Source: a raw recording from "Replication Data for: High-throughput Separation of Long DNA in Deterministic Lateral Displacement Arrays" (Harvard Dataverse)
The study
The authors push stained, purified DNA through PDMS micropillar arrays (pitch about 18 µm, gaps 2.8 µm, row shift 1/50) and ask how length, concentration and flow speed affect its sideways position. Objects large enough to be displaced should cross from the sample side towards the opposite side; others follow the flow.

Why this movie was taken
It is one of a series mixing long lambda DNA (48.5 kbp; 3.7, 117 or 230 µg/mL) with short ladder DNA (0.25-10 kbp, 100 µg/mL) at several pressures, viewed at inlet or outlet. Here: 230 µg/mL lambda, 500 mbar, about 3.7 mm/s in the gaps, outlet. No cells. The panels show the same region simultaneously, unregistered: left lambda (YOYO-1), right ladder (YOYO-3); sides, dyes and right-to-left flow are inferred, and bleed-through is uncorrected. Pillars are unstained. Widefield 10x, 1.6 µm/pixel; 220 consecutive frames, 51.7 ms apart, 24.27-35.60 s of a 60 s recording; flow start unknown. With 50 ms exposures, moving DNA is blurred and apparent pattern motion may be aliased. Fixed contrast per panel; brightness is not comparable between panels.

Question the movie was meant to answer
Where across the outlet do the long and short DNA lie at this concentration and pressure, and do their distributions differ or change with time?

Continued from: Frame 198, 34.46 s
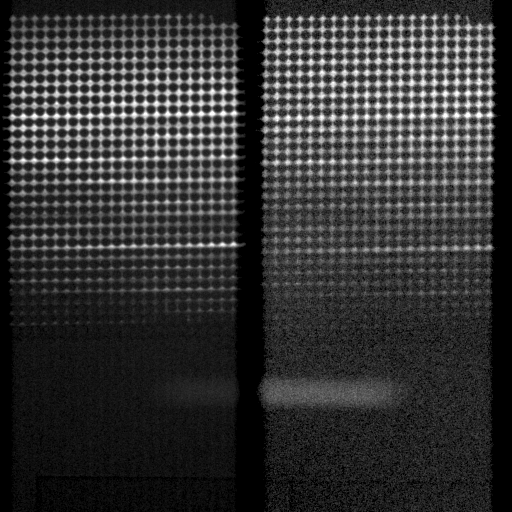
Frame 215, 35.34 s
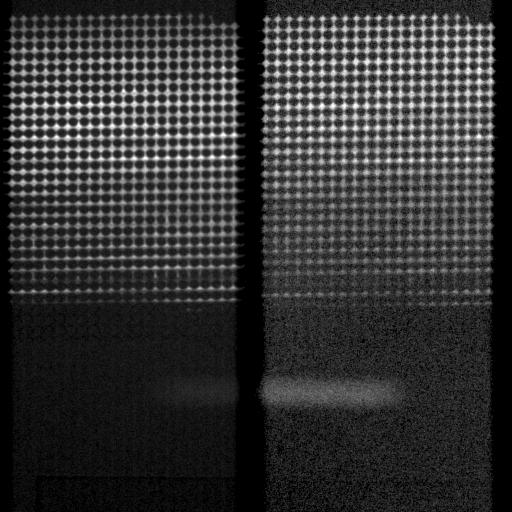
Lambda's edge hands over outward once more, while its core makes a separate inward and outward swing. The dominant edge lane is still strongly fed at 34.62 s, begins draining from upstream at about 34.67 s, is partly refed, including near 35.03 s, and has become weak by 35.34 s. A lane about four rows further out strengthens from upstream at 35.19 s and now spans the view, with a depleted row inside it where streaks between pillars suggest some local crossing. The row just beyond it receives repeated short pulses from about 34.6 s. The weak outermost rows seen at 34.46 s have mostly emptied, so the limit retreats one to two rows even as the edge lane strengthens.

At the core, dense DNA enters closer to the sample wall at 34.93 s and is fed again at 35.19 s. Its upstream supply falls only after about 35.24 s, as stretches enter further out, returning the dense lanes near the 34.46 s position. Upstream elastic redistribution remains the likelier guess, with clumpy supply possible.

Ladder repeats both changes, its outer lanes faintly. Lambda's dense stream still extends further than ladder's, but uncorrected bleed-through leaves ladder's true outer limit uncertain.

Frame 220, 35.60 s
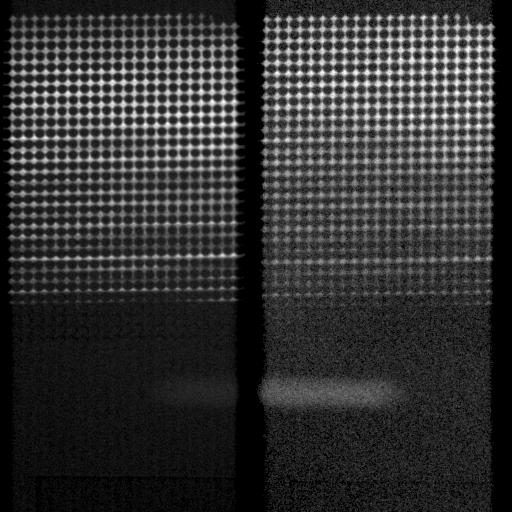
Lambda's edge shifts back toward the sample wall as its core again retreats, so the final interval ends in another rearrangement rather than a settled pattern. The lane about three rows inside the edge lane strengthens and spans the view by 35.50 s, becoming dominant by 35.60 s. The former edge lane persists more weakly, and the outer limit holds. A short packet just beyond the new dominant lane travels roughly 1.5-2 mm/s, as expected for DNA carried by the flow, while another lane about three rows closer to the wall fills from upstream.

At the core, the outer dense lane weakens from upstream, remaining densest downstream at 35.55 s, and the densest incoming DNA lies a few rows closer to the wall by 35.60 s. Lanes switching separately fit upstream elastic redistribution, though clumpy supply remains possible.

Ladder's core retreats too, and it shows the dominant lane. Over these 11 s lambda's dense stream reaches further out, but neither distribution becomes steady, and bleed-through leaves ladder's true limit unresolved.

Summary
DNA in this array leaves at a lateral position set by how it meets the tilted pillar lines: small molecules should follow the average flow, large ones should be bumped along. The array is about 29 rows (0.5 mm) wide. Throughout 24.27-35.60 s lambda was densest about a quarter to two-fifths of the way across, but carried narrow lanes to within a few rows of the far edge, with one brief excursion a row further at 34.31-34.46 s. Its outer limit therefore lies near the far edge of the array. Lanes one or a few rows wide filled and drained from upstream as DNA travelled leftward, typically at 1.2-1.6 mm/s in the dense core and 2.0-2.4 mm/s in the sparse outer rows, possibly because dense DNA thickens the fluid. Some lanes lasted tenths of a second; others were fed for many crossing times. Core and edge often shifted independently, separating by 28.20 s and finishing further out together at 30.79 s. With the same sample at 50 mbar, most rows fluctuate several-fold less, even allowing for slower transit. This favours flow-driven elastic rearrangement of overlapping lambda coils, as in concentrated DNA in related pillar arrays (PMC10893274, PMC10603618), over clumpy sample alone, but does not prove it.

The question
The movie answers much of it. Both distributions overlap on the sample side. Lambda's strong lanes reach about four-fifths of the way across, while ladder is brightest within about ten rows of the wall and falls to half near row 14 of 29 (near row 11 if the outermost ladder lanes are taken as pure bleed-through). Ladder stays bright beside the wall, where lambda is dimmer, which lambda bleed-through alone cannot explain. Both patterns fluctuate within tenths of a second; lambda's dense core lies about one row further out in the last third. Separation is incomplete. In the 3.7 µg/mL, 50 mbar movie, lambda peaks near mid-array and is almost absent beside the wall where ladder peaks, so separation there is cleaner. At 230 µg/mL and 50 mbar lambda reaches the last rows. Without inlet views, displacement is not measured, and concentration and speed differ together in some comparisons.

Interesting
1. Lambda lanes a few rows apart switch on separate schedules (28.25-28.51 and 31.00-31.36 s), with similar unsteadiness at 117 µg/mL and 500 mbar but much less at 50 mbar. An elastic instability is the likelier cause, with moderate confidence. Faster recording at inlet and outlet with tracer beads, and dilute lambda at 500 mbar, would test it.

2. Lambda in the outermost lanes forms thin strips filling mainly the sample-wall half of each pore, with a flat far edge (24.27, 32.24 s). DNA being displaced may be pressed against the sample-side pillars by fluid crossing the tilted lines. I am fairly sure of the asymmetry, less so of the mechanism. High-magnification, short-exposure imaging of sparsely labelled lambda would show molecular paths.

3. Ladder lanes and core swings follow lambda's closely (26.91, 30.17 s). The outermost ladder lanes, at about half of lambda's displayed signal, could be entirely bleed-through. In the outer core ladder changes by about 0.8 of lambda's change, so some short DNA probably swings with lambda, unless the two light paths differ across the field. Confidence is moderate for the core and low for the edge. Single-dye controls and swapped dyes would settle it.

